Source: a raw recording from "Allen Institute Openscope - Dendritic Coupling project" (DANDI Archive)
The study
Awake, head-fixed mice, free to run on a wheel, watch Gabor-patch sequences or natural movies to which they were habituated and whose patterns are violated in later sessions. Two depths of a visual area are imaged at once to compare apical dendrites with cell bodies.

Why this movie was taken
It is one of many sessions in the collection, not chosen for what it shows. Female mouse 621602 (Rbp4-Cre;Camk2a-tTA;Ai93, 167 days old), lateromedial visual area; layer 5 pyramidal neurons express GCaMP6f (brighter when calcium rises). Left panel: nominal depth 7 µm, aimed at apical dendrites. Right: 331 µm, aimed at cell bodies. Bright cells can ghost at the same spot in the other panel. Two-photon, 11.2 Hz, 3 raw frames averaged per frame; 160 frames, 0 to 42.55 s, excerpted from a longer session. Motion-corrected and denoised by the authors; contrast fixed, set separately per panel. Scale not recorded. Films, with 1 s blanks between: 'Touch of Evil' forward 0.8–9.8 s; 'flower' reversed 10.8–19.8 s; 'worms' reversed then forward 20.8–29.8 s; 'Touch of Evil' reversed then forward 30.8–39.8 s; 'Touch of Evil' forward then reversed from 40.8 s to the clip's end. Recorded mean running speed: 0 cm/s throughout.

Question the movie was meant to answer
Does coupling between apical dendrites and cell bodies depend on how well visual input matches predictions?

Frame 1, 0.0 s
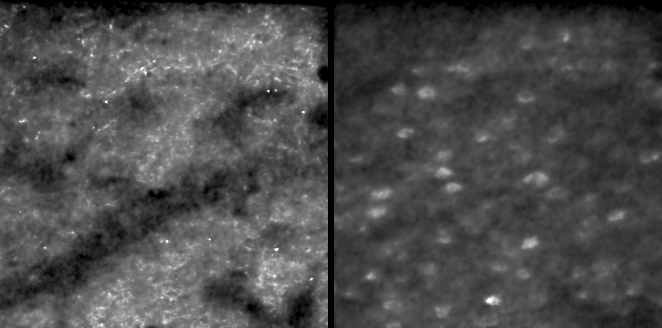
Layer 5 pyramidal neurons span much of the cortical depth: the cell body sits deep and sends an apical dendrite up to branch into a tuft near the pia. From other work, basal dendrites receive much of the feedforward and local input, while tufts receive much of the long-range feedback. Back-propagating spikes and dendritic calcium spikes link the two compartments. If feedback carries predictions, a film played in reverse might change that coupling, and GCaMP6f reports the calcium on both sides.

In the superficial plane, the tufts form a dense mesh of fine processes and bright puncta, probably short dendritic segments or branches crossing the plane. The broad dark bands running through it are most likely surface vessels, which contain no indicator and shadow the tissue. Deeper, a few dozen scattered somata stand out from hazy neuropil, and some look ring-like, as expected when GCaMP is kept out of the nucleus.

The mouse is still, and the first listed film begins at 0.8 s, so this is a pre-film state. A few somata are much brighter than the rest, but a single frame cannot separate recent firing from high indicator expression. Nor can it show which tuft belongs to which soma.

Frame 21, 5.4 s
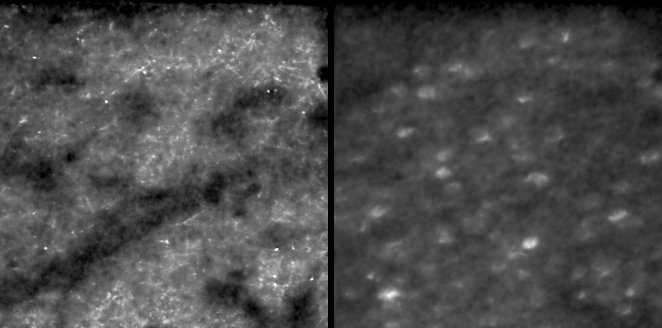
Individual layer 5 neurons are firing sparsely and at different times, probably in brief bursts, rather than as one population. The soma that was brightest before the film has faded by 0.8 s, so its glow was mostly a calcium transient. A soma at one side of the field flares by 1.1 s, about 0.3 s after film onset, holds until about 2.4 s, then decays over the next second or two; another, near the opposite lower corner, flares by 4.0 s and is already dimming at 5.4 s. Such decay fits calcium being cleared once spiking stops. A third soma stays bright throughout, which suggests high expression or sustained firing.

The cells may prefer different film moments, but one pass cannot separate this from spontaneous firing.

The tuft mesh shows no comparable widespread rise. Patches brighten in the superficial plane with both flares, but at the same positions as the somata, so they are probably ghosts. A short process at 1.6–1.9 s and a small spot near 4.0 s also light up weakly, over no flaring soma, so slight dendritic activity may accompany these bursts.

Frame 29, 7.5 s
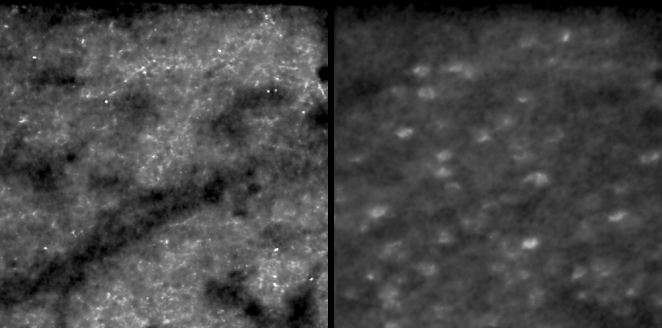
Short stretches of individual superficial processes now fire brief calcium events of their own, while the rest of the tuft mesh stays near baseline. Between 5.6 and 6.2 s, a thin process beside the large vessel lights up along its visible length, as do a patch near the vessel's end and a branched piece at the field's edge. All three are dimming strongly by 6.7 s. A separate process at that edge, farther up, then brightens at 6.7–7.2 s and fades.

Unlike the earlier patches, these are sharp and elongated with no matching bright soma at the same deep position, so ghosting is unlikely. The simultaneous pieces may be branches of one tuft; back-propagating spikes or dendritic calcium spikes could cause this, and an axon is possible too.

No soma in the deep plane flares comparably at 6.2 s, but the parent soma may lie outside it. The lower-corner soma keeps decaying, nearly to baseline, as calcium is cleared.

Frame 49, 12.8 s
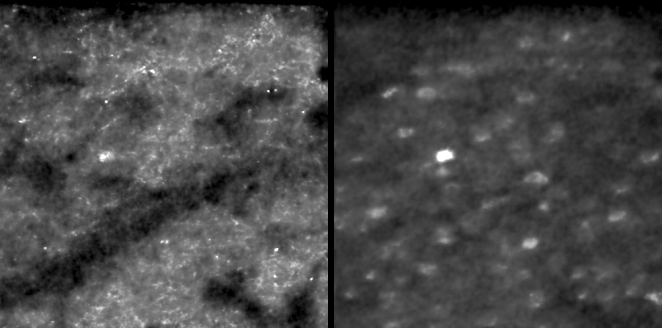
Several layer 5 neurons fire almost together late in the first film, this time alongside tuft activity. By 8.3 s three well-separated somata have flared, and in the superficial plane two groups of sharp branches light up, one at the field's edge where a process flared about a second earlier. None of these branches lies over a flaring soma, so ghosting is unlikely. The coincidence would fit somatic spikes reaching the tufts, but shared input to unrelated cells would look the same, and no branch can be traced to a soma.

The branches are dim by 9.4 s. Two of the somata fade quickly, while the third brightens again at 9.6 s and declines over about 3–4 s, so it probably fired further spikes. A fourth soma flares at 8.8–9.1 s, after the branches.

In the blank no soma flares strongly, but a small superficial spot lights at 10.4–10.7 s over no flaring soma, so brief local activity occurs without a film. About 1.5 s into the reversed 'flower' film, a different soma brightens steeply between 12.0 and 12.3 s, joined by one in a lower corner and, more weakly, a third. The superficial match of the steep one is probably a ghost. One onset cannot show a response to reversal.

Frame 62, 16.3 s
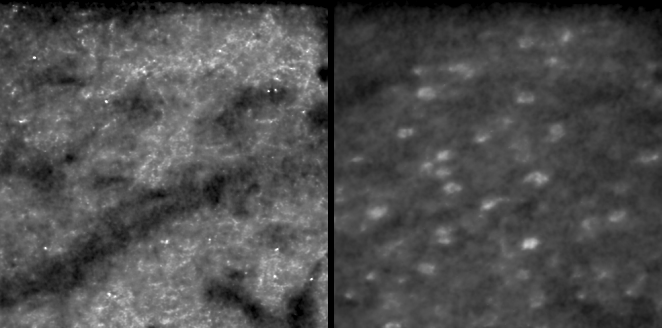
Activity passes from one layer 5 neuron to another during the reversed 'flower' film, and a brief tuft event falls within the sequence. The soma that rose at 12.8 s is still bright at 13.4 s, then declines to near its dim neighbours by 15.3 s. Meanwhile a small soma flares at 13.4 s, a rounder one rises from 13.9 s to a peak at 14.5 s, and an elongated one brightens slightly from 13.6 s, then surges after 14.5 s to peak at 15.0 s. A tapered process on this last cell, probably a proximal dendrite, brightens with it. The staggering would fit different preferred film moments, but also spontaneous firing.

In the superficial plane, the patch over the first soma fades with it, supporting a ghost. At least three short, sharp branches light up together at 13.9–14.5 s, strongest at 14.2 s, as the rounder soma climbs. They lie beside flaring or fading somata rather than over them and are gone by 14.7 s, so they are probably dendritic. This second coincidence between the depths could reflect that cell's tuft, dendritic events in other cells, or shared input. By 16.3 s most flares have subsided, so calcium clearance is outpacing new firing.

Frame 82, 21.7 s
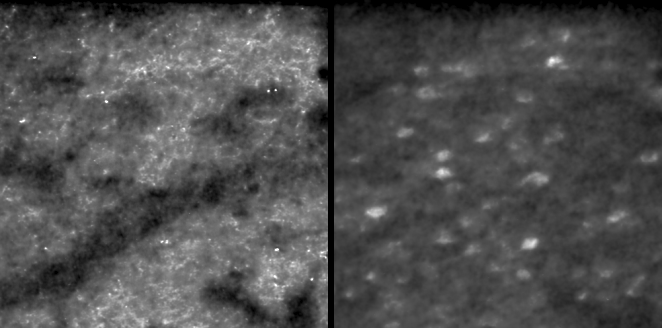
The layer 5 neurons fire only sparsely late in the reversed 'flower' film, then several fire in near-coincidence around the next film's start. Until 18.2 s old transients decay, including that of the elongated cell, while one soma flares twice, near 16.6 and 17.7 s, and another at 17.7 s. One soma then flares sharply by 19.0 s and falls close to baseline by 20.9 s, as expected after a brief burst; another flares at 19.8 s, as the film ends.

A smaller soma peaks at 20.6 s, still in the blank, and by 20.9 s two adjacent somata and one farther to the side have joined it; all are dimmer by 21.7 s. 'Worms' began only about 0.1 s before 20.9 s, so firing had already begun in the blank, and the later cells may be responding to its end rather than to the reversed content. A different soma flares at 21.4–21.7 s.

Small superficial spots brighten at 20.6 s, then sharp branches at the superficial field's edge light up at 20.9–21.1 s and fade by 21.7 s. The brightest lies over no flaring soma, so it is probably dendritic. This third clear coincidence fits soma–tuft coupling, but also shared input to unrelated cells.

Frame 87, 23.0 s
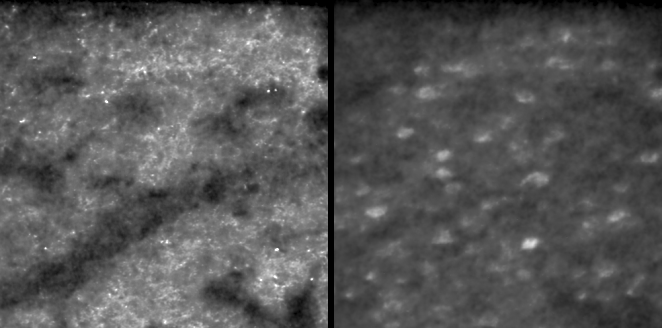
The layer 5 population goes quiet about 1–2 s into the 'worms' film, as calcium clears from the cells that fired around its start. The soma that flared at 21.7 s has lost much of its brightness by 21.9 s and is close to its neighbours by 23.0 s. Such a rapid fall fits a brief burst with no sustained firing after it, since GCaMP6f itself decays over a few tenths of a second. The lower of two adjacent somata and another farther to the side also dim, more gradually. The persistently bright soma hardly changes, so it still can't be sorted into high expression or ongoing spiking. A cell at the field's edge brightens modestly by 22.7–23.0 s, the only new somatic activity that stands out.

No superficial branch fires a clear event. A broad lift of the tuft mesh does begin after about 22.5 s, but the deep plane and the indicator-free vessels brighten by nearly the same amount, so most of it is probably shared background rather than tuft calcium. With both compartments quiet, this interval adds little about coupling, and the early reversed film does not visibly hold the population active.

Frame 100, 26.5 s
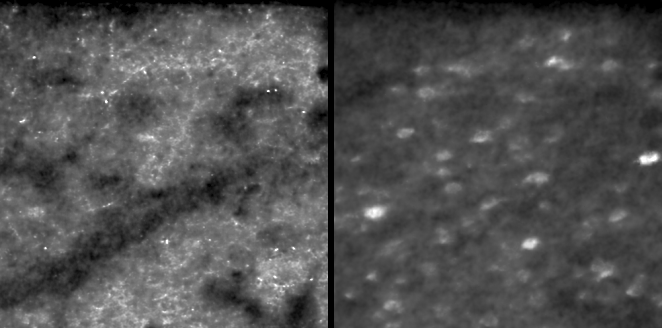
Two tuft events punctuate the reversed part of 'worms', the second joined by many somata. At 23.5–23.8 s a few short superficial branches light up as the persistently bright soma jumps, then eases, so firing probably adds to its high baseline. At 24.4–24.9 s, a fourth clear coincidence, several sharp branches light up together, mostly near the vessels at the field's lower edge, as at least six deep somata flare, including a small round one and a larger one at the same lower side. One branch cluster nearly overlies the larger soma, but it fades by 25.4 s while that soma surges again to a peak at 25.7 s, so a ghost cannot explain it. The branches' brevity suggests a dendritic spike or back-propagating burst; the soma's second surge suggests further firing, followed by decay through 26.5 s. Shared input remains possible.

A corner soma peaks at 25.7 s, and at 26.5 s two widely separated somata flare, with a weaker rise in a third. If the film turns forward midway, near 25.3 s, the branch events precede the turn and these flares follow it by about a second, but one pass cannot tie them to direction. No sharp branch accompanies them; the soft superficial patches match soma positions, so are probably ghosts.

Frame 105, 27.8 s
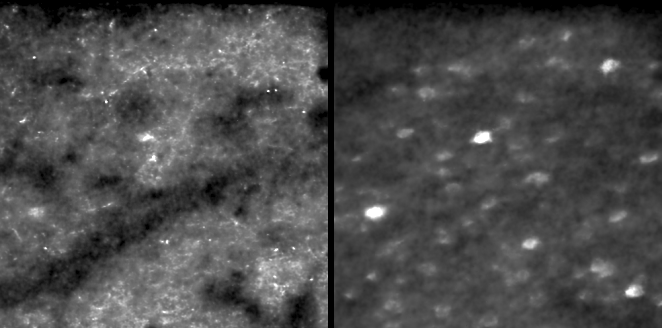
Two layer 5 neurons fire strongly as separate superficial processes light up, a fifth clear coincidence between the depths. The lower lateral soma, already bright at 26.5 s, rises further through 27.0 s, while the central one starts up at 26.8 s and surges by 27.0 s, with a thin process beside it, probably a proximal dendrite. Both ease only slightly by 27.8 s, though clipping hides part of any fall, suggesting larger bursts or continued spiking.

In the superficial plane, one sharp process appears at 26.8 s and another, beside the large vessel, joins at 27.0 s; both dim by 27.6 s and are gone by 27.8 s, well ahead of the somata. Neither overlies a bright soma, unlike the two soft patches matching these cells, which are probably ghosts. The timing fits back-propagating bursts or dendritic spikes, but shared input remains possible.

Activity then moves on: a superficial patch with no soma match brightens from 27.6 s, and two other somata flare by 27.8 s. This is probably within the forward half of 'worms', but one pass cannot assign a cause.

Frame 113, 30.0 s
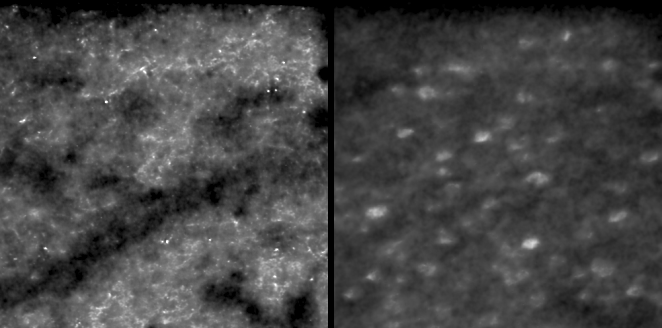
Calcium clearance dominates the layer 5 population over the last two seconds of 'worms', after one more brief bout of firing. By 28.1 s the corner soma brightens further and a larger neighbour flares beside it. The neighbour's tapered process, probably a proximal dendrite, lights up too and is still bright at 28.6 s as the soma begins to fade, so calcium entered both compartments. Both cells dim strongly by 29.2 s. A few other somata rise only modestly between 28.1 and 28.6 s.

The lateral soma loses most of its extra brightness by 28.9 s and the central one more slowly, by about 29.4 s, so any strong firing had probably ended by about 28 s. The superficial patches over them fade in parallel, supporting ghosts, while the patch without a soma match is gone by 28.6 s.

No sharp superficial branch clearly accompanies the corner pair: somatic flares can occur without visible tuft activity, although their tufts may lie outside this plane. The persistently bright soma holds steady. The film ended only 0.2 s ago, too recently to judge any offset response.

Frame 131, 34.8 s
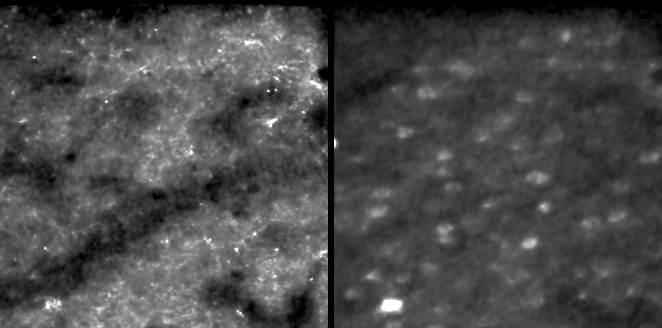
Superficial branches across much of the field light up in a staggered sequence from 34.0 s, the most widespread sharp tuft activity so far, in the reversed film's fourth second. A few branches near the middle brighten first, others join lower down at 34.3–34.5 s, and those toward the field's edge peak at 34.8 s. Somata fire within the same sequence: a small round one peaks at 33.7–34.0 s, a second flares at 34.3–34.5 s, and a low-lying one becomes extremely bright by 34.5–34.8 s along with a cell at the deep field's edge. The soft patches over the round and low-lying cells are probably ghosts, but most sharp branches overlie no flaring cell. Because the branches do not all peak together, several tufts receiving input in turn fits better than one dendritic spike spreading through a single tuft.

Earlier, the cells stay quiet through the blank. A triangular soma flares by 31.6 s, then its neighbour and a central cell join it by 32.4 s, all fading strongly by 33.2 s. One edge branch lights at 31.8–32.4 s, dims, then lights again at 34.8 s alongside different somata, so coincidence alone cannot identify its parent. The widespread event precedes the film's turn, if that falls near 35.3 s.

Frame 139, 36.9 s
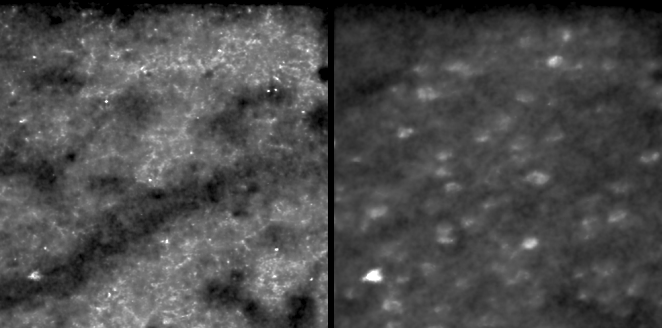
The widespread tuft event is brief: the layer 5 branches dim from 35.1 s and have mostly rejoined the mesh by 35.6 s. The very bright low-lying soma holds at 35.1 s, then has lost more than half its extra brightness by 35.6 s and most of it by 36.1 s, along with its superficial ghost. The cell at the deep field's edge fades too. This shared decline fits calcium clearance after a burst, with no sustained firing in either compartment.

One soma toward the side of the field flares at 35.1–35.3 s, just as the branches fade, and declines by 35.6 s. After a lull, two distant somata fire by 36.7 s: an upper one, already easing at 36.9 s, and a triangular one still climbing. The superficial patch over the triangular cell is probably its ghost, and no clear branch event accompanies either flare.

If the film turns near 35.3 s and retraces its scenes, those of the tuft event would return between about 35.5 and 36.6 s. No comparable event appears then, so a simple scene-locked response looks less likely, though direction or adaptation could matter.

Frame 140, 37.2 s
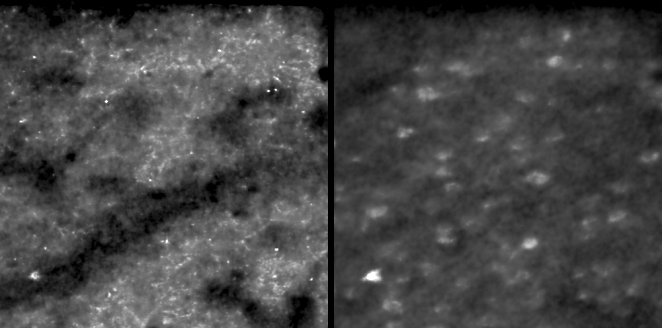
The layer 5 population adds no clear new firing over this third of a second; it is mostly clearing calcium from the two somata that fired last. The upper soma keeps dimming toward its neighbours, as expected after a brief burst. The triangular soma has stopped climbing but stays almost as bright, so its calcium entry is now roughly matched or slightly exceeded by clearance. It probably fired later or more strongly than the upper cell, though 0.3 s is too short to tell a slow decay from a few further spikes.

The soft superficial patch over the triangular cell stays bright with it, which still fits a ghost. No sharp branch lights up; the mesh is slightly dimmer overall, but that is diffuse and close to flicker. This cell's burst therefore has no visible tuft counterpart so far, although its tuft may lie outside the imaged plane.

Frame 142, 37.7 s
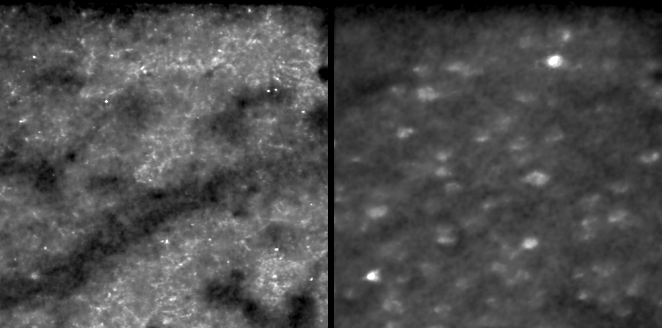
An upper layer 5 neuron fires strongly while the triangular cell clears its calcium, so activity again passes between individual cells. The upper soma, probably the one that fired near 36.7 s, was only moderately bright at 37.2 s. It climbs by 37.5 s and becomes the brightest cell in the plane by 37.7 s. Calcium still rising across half a second fits several spikes or a burst rather than one spike, and if this is the same cell, it had stopped firing only briefly.

The triangular soma shrinks and dims but stays bright, while its superficial patch loses more than half its brightness. That parallel decline still favours a ghost; the soma's bright core is clipped, hiding how far it has fallen.

A soft superficial patch rises at the upper cell's own position, probably its ghost, but no sharp branch clearly brightens with it. Strong somatic firing thus again lacks a visible tuft partner, but this cell's tuft may lie outside the plane. This is probably the forward half, though one pass cannot link the firing to direction.

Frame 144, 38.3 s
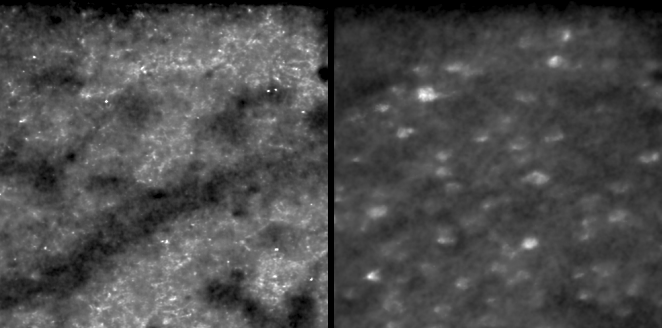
Firing passes to another layer 5 neuron as the upper cell clears its calcium, and a small superficial branch lights up at about the same time. A soma across the field brightens by 38.0 s and rises a little further by 38.3 s, so calcium entry still slightly outpaces removal in what was probably a short burst. Its thin tapered process, probably a proximal dendrite, brightens with it at 38.0 s but is already dimmer at 38.3 s. A thin dendrite has more membrane per volume, so it can extrude calcium faster than a soma, which would explain this lead. Two small somata also rise modestly by 38.3 s.

The upper cell stays bright at 38.0 s and falls steeply by 38.3 s, so its strong firing had ended by about then, and the triangular soma keeps declining.

In the superficial plane, a short arched branch at the field's edge brightens at 38.0–38.3 s over no flaring soma, with a weaker process elsewhere. They are probably dendritic, and calcium also enters the new cell's proximal dendrite, but nothing ties either branch to that cell, and shared input or chance could pair them.

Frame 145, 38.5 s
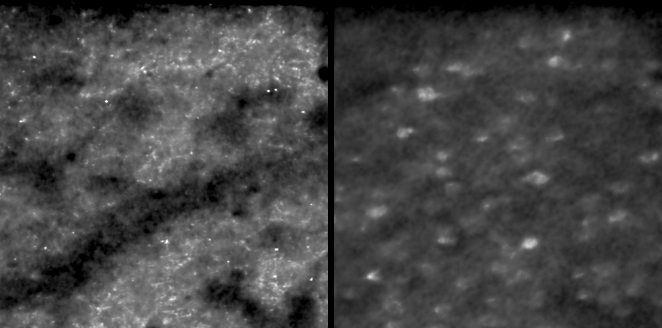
The layer 5 neurons add no clear new firing over this quarter of a second, and calcium clearance has taken over. The soma that was still rising at 38.3 s now loses most of its extra brightness, and its tapered process has faded further toward the neuropil. This fits a short burst that ended by about 38.3 s, and it is consistent with the thin dendrite having cleared its calcium ahead of the cell body. The upper soma eases further. The small somata that had risen modestly slip back toward their surroundings, so they probably fired only a spike or two. The persistently bright soma barely changes.

In the superficial plane, no new sharp branch lights up, and the arched branch at the edge has returned to the mesh, faster than the upper and triangular somata are fading. The mesh darkens, but the vessels and the deep plane darken by nearly the same amount, so this is probably shared background rather than falling tuft calcium. The latest somatic burst has therefore come and largely faded alongside only a small superficial event, with no widespread tuft activity.

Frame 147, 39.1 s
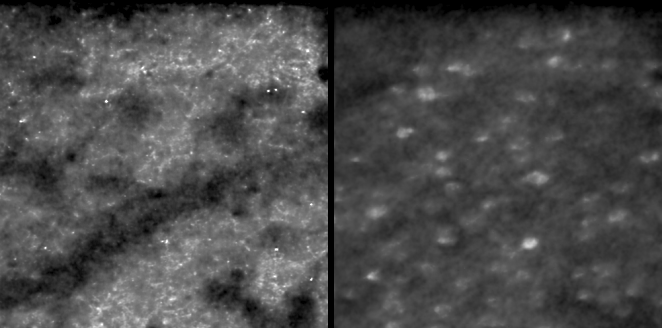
The layer 5 population stays quiet late in the film, and calcium clearance continues with no clear new somatic burst. The soma that fired near 38.0 s dims further by 39.1 s and its tapered process has almost merged with the neuropil, so any spiking since 38.3 s was too weak to offset calcium removal. The upper and triangular cells also fade a little more. The persistently bright soma holds steady while these neighbours decay, which favours high expression or steady firing over one slowly clearing burst.

In the superficial plane, a single spot and a few short segments near the field's edge begin to brighten weakly at 39.1 s, over no flaring soma, so a few dendritic branches or axonal swellings may be active. The large vessel and the tissue beside it also look paler by 39.1 s, but the vessel has no indicator and the deep plane lifts too, so this diffuse change is more likely shared background than tuft calcium entry. With the somata quiet, the interval gives no clear test of coupling.

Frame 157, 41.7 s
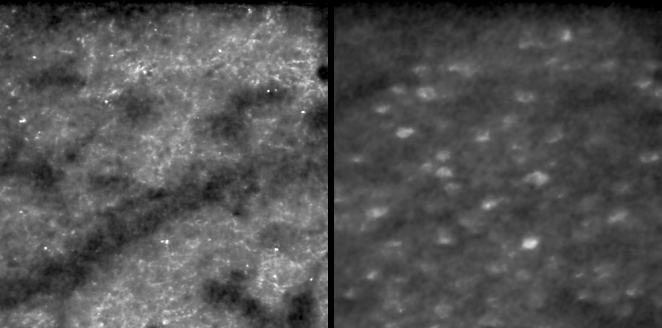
Layer 5 neurons resume sparse, staggered firing as the film gives way to the blank. By 39.9 s, one soma brightens and a small one near the deep field's lower edge flares. The small cell fades by 40.4 s, fitting a brief burst, while the first peaks then and declines by 40.9 s, suggesting further spikes during the blank.

A central soma rises modestly from 39.6 s, surges by 40.9 s with its short tapered process, probably a proximal dendrite, and has lost more than half of that surge by 41.7 s. The new film had begun only about 0.1 s before that peak was seen, and the rise started earlier, so visual onset alone cannot explain it. Firing through a blank instead fits spontaneous activity or an offset response, which one pass cannot separate. By 41.7 s two other somata brighten modestly.

A faint group of superficial segments near the field's edge peaks at 39.3 s and fades by 39.9 s, before these somata peak. No sharp branch clearly joins the flares themselves, so this firing, too, lacks a clear tuft counterpart; the parent tufts may lie outside the plane.

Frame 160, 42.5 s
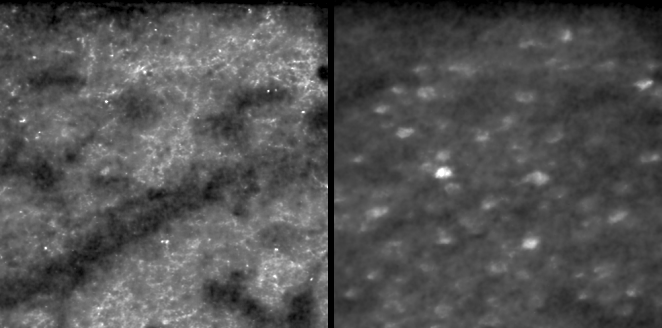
Two layer 5 neurons fire close together early in the new film, and this time one superficial process joins them. A soma left of the deep plane's centre, flanked by dimmer neighbours, brightens by 42.0 s, surges by 42.3 s and is already easing by 42.5 s, which fits a strong, short burst. A cell at the deep field's edge rises alongside it and stays bright. The central soma of the previous bout keeps clearing its calcium.

The soft superficial patch at the surging cell's position appears and fades with it, so it is probably a ghost. A thin process at the superficial field's edge lights by 42.3 s and is brighter at 42.5 s, over no flaring soma, so it is probably dendritic. Its later rise argues against a tuft event triggering the burst, but it may belong to another cell.

The soma that flared 0.3 s into this film's first showing lies elsewhere and stays near baseline now, through the same opening scenes. That argues against a reliable response of that cell to those scenes, although one repeat cannot exclude adaptation or a weak preference.

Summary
Layer 5 pyramidal neurons combine input near their deep somata with largely feedback input to superficial tufts; spikes and dendritic events can link the two, and GCaMP6f reports calcium in both. Here somata fired sparse, staggered bursts throughout, in a still mouse, while most of the tuft mesh stayed near baseline.

Tuft branches lit alone at 5.9–6.4 s. Branches and somata were then active close together at about 8.3, 14.2, 20.9, 24.6, 26.8–27.0 and 34.0–35.1 s; the last was the most widespread tuft event, spreading over about 0.8 s from site to site and largely over by 35.6 s. Smaller pairings occurred at 23.5, 38.0 and 42.3–42.5 s. Other bursts, near 28.1, 37.7 and 40.9 s, had no clear branch partner.

Between bouts, such as 23.0, 30.0 and 38.5 s, calcium clearance dominated. Somata also fired in or near blanks, around 20.6–20.9 and 39.9–40.9 s. Soft superficial patches matching soma positions were probably ghosts. A broad brightening near 22.5–26 s was nearly equal in mesh, vessels and the deep plane, so it was probably mostly shared background.

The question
This movie does not answer it. Branch and somatic onsets cluster in time more than shifting one record against the other predicts (correlation 0.42, against 0.19 for 95% of shifts), yet either can rise alone (tuft at 6.2 s; somata at 28.1 and 37.7 s). Similar clustering (0.34) appears in another session of this mouse with forward films only, so it does not require reversal.

In V1, almost all layer 5 tuft events were also seen in the soma, about 40% of somatic events faded before reaching the tuft, and visual stimulation left this coupling unchanged [PMC6974354]. Somatic bursts without branches fit that asymmetry; a tuft event without a soma may mean that its parent lies outside the plane. No branch can be traced to a soma, shared input would look the same, and direction is confounded with scene and time. The background does not say what this mouse had learned to expect, so reversed cannot be equated with unpredicted. An answer needs matched soma–tuft pairs and many repeats.

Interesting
1. The same positions fire during different films, but not reliably with one scene: the soma bright at 42.5 s was also bright at 21.1 s, and the upper soma of 21.7 s fired again near 36.7 and 37.7 s, yet the soma that flared at 1.1 s stayed quiet when that film's opening returned at 40.8 s. This could mean broad tuning, adaptation or film-independent firing. Reuse of the positions is fairly certain; the cause is not. Repeat each film and blank, then compare reliability across trials.

2. Scattered branches lit in sequence from 34.0 to 34.8 s while several somata also fired in turn. Sibling branches of one tuft usually rise together [PMC6974354], so several tufts driven one after another is a reasonable guess. The staggering is clear; its origin is not. Reconstruct sparsely labelled cells, or silence feedback axons.

3. A tapered process, probably a proximal dendrite, dimmed by 38.3 s while its soma was still rising, yet another stayed bright as its soma began to fade at 28.6 s. Clearance or dendritic input may differ between cells. Confidence is low, given soma clipping in the second cell. Test with faster, unaveraged imaging and evoked spike trains.

